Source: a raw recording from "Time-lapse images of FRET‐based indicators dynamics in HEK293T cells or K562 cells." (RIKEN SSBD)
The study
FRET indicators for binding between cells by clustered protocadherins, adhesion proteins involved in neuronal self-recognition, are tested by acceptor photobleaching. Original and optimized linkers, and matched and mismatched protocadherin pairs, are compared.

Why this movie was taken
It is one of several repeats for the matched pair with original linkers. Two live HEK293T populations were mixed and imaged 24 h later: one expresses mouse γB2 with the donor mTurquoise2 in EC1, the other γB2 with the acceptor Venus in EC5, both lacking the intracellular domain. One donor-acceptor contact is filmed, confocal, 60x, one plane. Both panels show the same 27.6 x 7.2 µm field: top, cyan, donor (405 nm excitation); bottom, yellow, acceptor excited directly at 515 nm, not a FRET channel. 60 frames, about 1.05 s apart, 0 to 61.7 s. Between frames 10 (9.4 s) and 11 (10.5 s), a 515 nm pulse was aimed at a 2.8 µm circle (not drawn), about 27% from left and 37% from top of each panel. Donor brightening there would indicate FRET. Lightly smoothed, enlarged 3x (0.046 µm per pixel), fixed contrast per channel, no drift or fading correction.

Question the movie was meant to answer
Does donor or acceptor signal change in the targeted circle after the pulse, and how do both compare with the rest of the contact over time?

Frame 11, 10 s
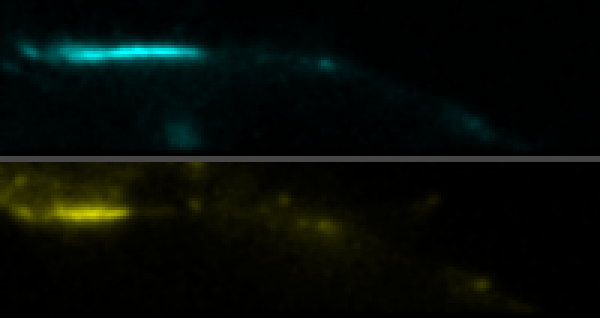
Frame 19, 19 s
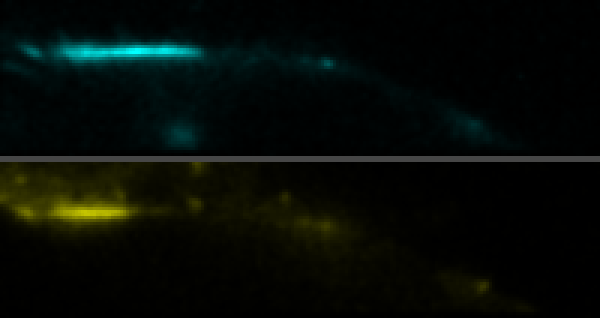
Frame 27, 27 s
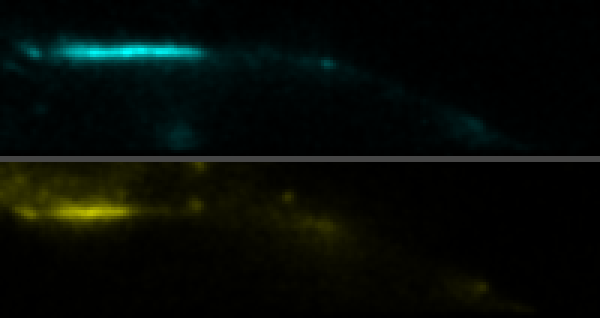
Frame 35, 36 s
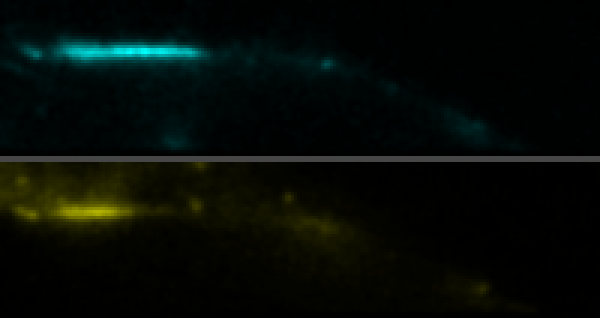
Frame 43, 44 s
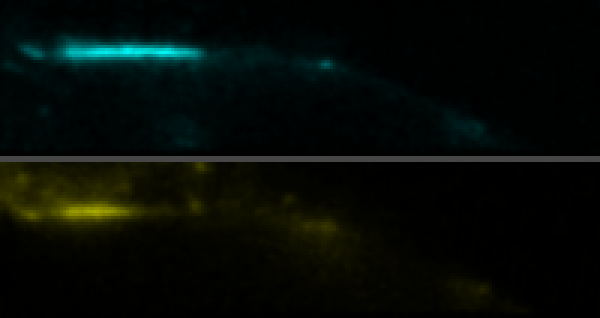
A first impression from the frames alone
Later donor changes do not fit a simple FRET account. The step at the pulse looks like FRET, but the following 51 s fit less well. In the notes, unbleached Venus falls to about 60% of its starting level. If losing about 90% of Venus gives a 13% donor gain, proportional dequenching predicts roughly a 5% donor rise next door. The neighbour instead ends 2-4% dimmer. If donor bleaching of roughly 8-9% hides that rise, the target should lose at least as much, because unquenched donors are not protected by FRET. The target instead goes from about 13% to 17-18%. The roughly 10% of Venus left after the pulse can supply only about 1-2% more. So either donor moved or changed focus differently in the two segments, or dequenching is not proportional to Venus loss, or part of the step is a direct effect of the pulse on mTurquoise2. The percentages come from the notes; the predictions are inference.

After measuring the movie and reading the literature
Odd donor drift probably from a shrinking contact
In this one movie the bleached patch keeps brightening while its neighbour dims, but the contact shortens by about 3% and the difference disappears when its moving ends are followed; none of five sister movies shows the pair of changes.

Two cells meet; one carries protocadherin γB2 with a cyan donor, the other with a yellow acceptor. Bleaching the acceptor in a small circle should brighten bound donors. It does: Venus falls to 14%, donor rises about 13%, an efficiency of 12-13%, near the paper's 14.1%.

What could not be tested comes first: out-of-plane movement, and donor-only, acceptor-only or mismatched contacts. The cause given here is therefore an inference from one contact.

The first reader noticed that the next 50 seconds look wrong. In fixed windows that is correct: the target reaches 18% while the neighbour, having lost 40% of its Venus, ends about 5% below its start.

But the contact shortens. Its left end moves 1.35 +/- 0.20 raw pixels inward and its length falls about 3%. Following the moving ends and splitting the contact at a fixed fraction, the part with the target loses 1.9% of its donor and the other part 2.4%. The opposed trends are gone. Fixed windows on an undrifted recording can thus produce most of what was seen; a single optical section cannot show whether focus also changed.

This is not clean. A simple slide would raise the target by at most 1.7%, the target itself is almost back in place at the end, and local registration still leaves it 3.0 +/- 1.8% up. Sister contacts also move without this pattern. I put shortening and movement at about 65%.

None of five sisters combines a rising target with a dimming neighbour. After the pulse the target is level within about 1.5% in four of five and falls in the fifth, which argues against hidden donor bleaching. The unbleached neighbour brightens as imaging light fades its Venus, whatever band is used, in three of five: about 2% in one original-linker contact, and 6-8% and 7-12% in the two with optimized linkers. One is flat and one depends on the band. So the rise the reader asked for does occur in sisters, but it was not recovered in this movie.

A deficit remains: neighbours brighten less than proportionally in four of five sisters with every band, and here by 3-6 points. Several acceptors per donor, unbound Venus or optical blur could do this; none was tested. A direct pulse effect on the donor, known for CFP and Cerulean, could be part of the original-linker step.

The passages of the source paper read here measure only the circle over ten frames and do not discuss this. The nearest opened paper already shows that small shifts distort acceptor-photobleaching FRET (PMC2571114). Verdict: a real trace, probably mostly a movement artefact, with a small unresolved deficit and nothing new.

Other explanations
1. Donor bleaching hides the neighbour rise. About 15% as main cause. Against: target drift after the pulse is +1.0, -0.5, -0.5 and +1.4% in 4 of 5 sisters. For: the fifth target falls 9% (a contact tip, still -4% after local registration), and both halves of the main contact lose 2% between moving ends. It cannot explain opposed trends, since the unquenched target should bleach at least as much.

2. Dequenching not proportional to total Venus loss (several acceptors per donor, or unbound or out-of-focus Venus). About 35% that it contributes to the residue. For: neighbour temporal slope ratios 0.67, -0.03, 0.45, 0.67; at the pulse, intermediate Venus loss brightens donor less than proportionally (Post_09: 34% loss gives 12%, about 19% expected). Against: Post_07 ratio 1.19; sizes depend on band; different blur of the two channels can bend the spatial plot. Cannot make a neighbour dim.

3. Direct pulse effect on the donor, or Venus photoconversion. About 15% for part of the step; untested. CFP and Cerulean brighten 10-15% after YFP-wavelength light (PMC3072413). Against it as main cause with optimized linkers: steps there are 49-56%. The haze test is uninformative because contact blur enters it. Does not readily explain the late trends.

4. Focus change differing between segments. Plausible as part of the movement, untestable in one plane. Donor width grows in all four segments, least in T2, so it is not specific to the neighbour.

5. Lateral exchange: Venus recovers only 0.14 to 0.17; under 5%.

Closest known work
Nearest, opened: PMC2571114 (AccPbFRET). A few pixels of sample shift changed an acceptor-photobleaching efficiency from 14.6% to 5.7%, and it offers registration, donor-bleach and photoproduct corrections. Same kind of artefact; differs in using still image pairs of another sample. Nothing beyond this case is left as new.

PMC8593154 (opened): same assay, bleached circle only; no neighbour comparison in the passages read.

PMC5607329 (opened): donor rises as acceptors bleach during imaging of mTurquoise2 pairs. Same as the sister neighbours; differs in using tandem fusions.

PMC3072413 (opened): CFP and Cerulean brighten 10-15% after YFP-wavelength light without YFP; mTurquoise2 not seen in the passages read.

PMC2778011 (abstract opening only): anomalous transfer with several acceptors; relevant to rival 2.

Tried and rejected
Saturation, repeated frames: no explanation. My first account, that the target rise is mainly a sideways slide of the profile, is withdrawn: a slide gives at most +1.7%, and the bleach edge and target shift return to near their start by the end; the moving circle of a check used a hand-set 0.8 px ramp and is not relied on. My first claim that total donor is constant holds only in a fixed window; between moving ends it falls 2.1%. Local-baseline bands raise the 220_05 target (1.154 to 1.188) and reverse its neighbour. Post_07 target rises 2.5-2.8% by local registration, so 'flat' is approximate. Narrow band lowers Post_07 neighbour gain below prediction.

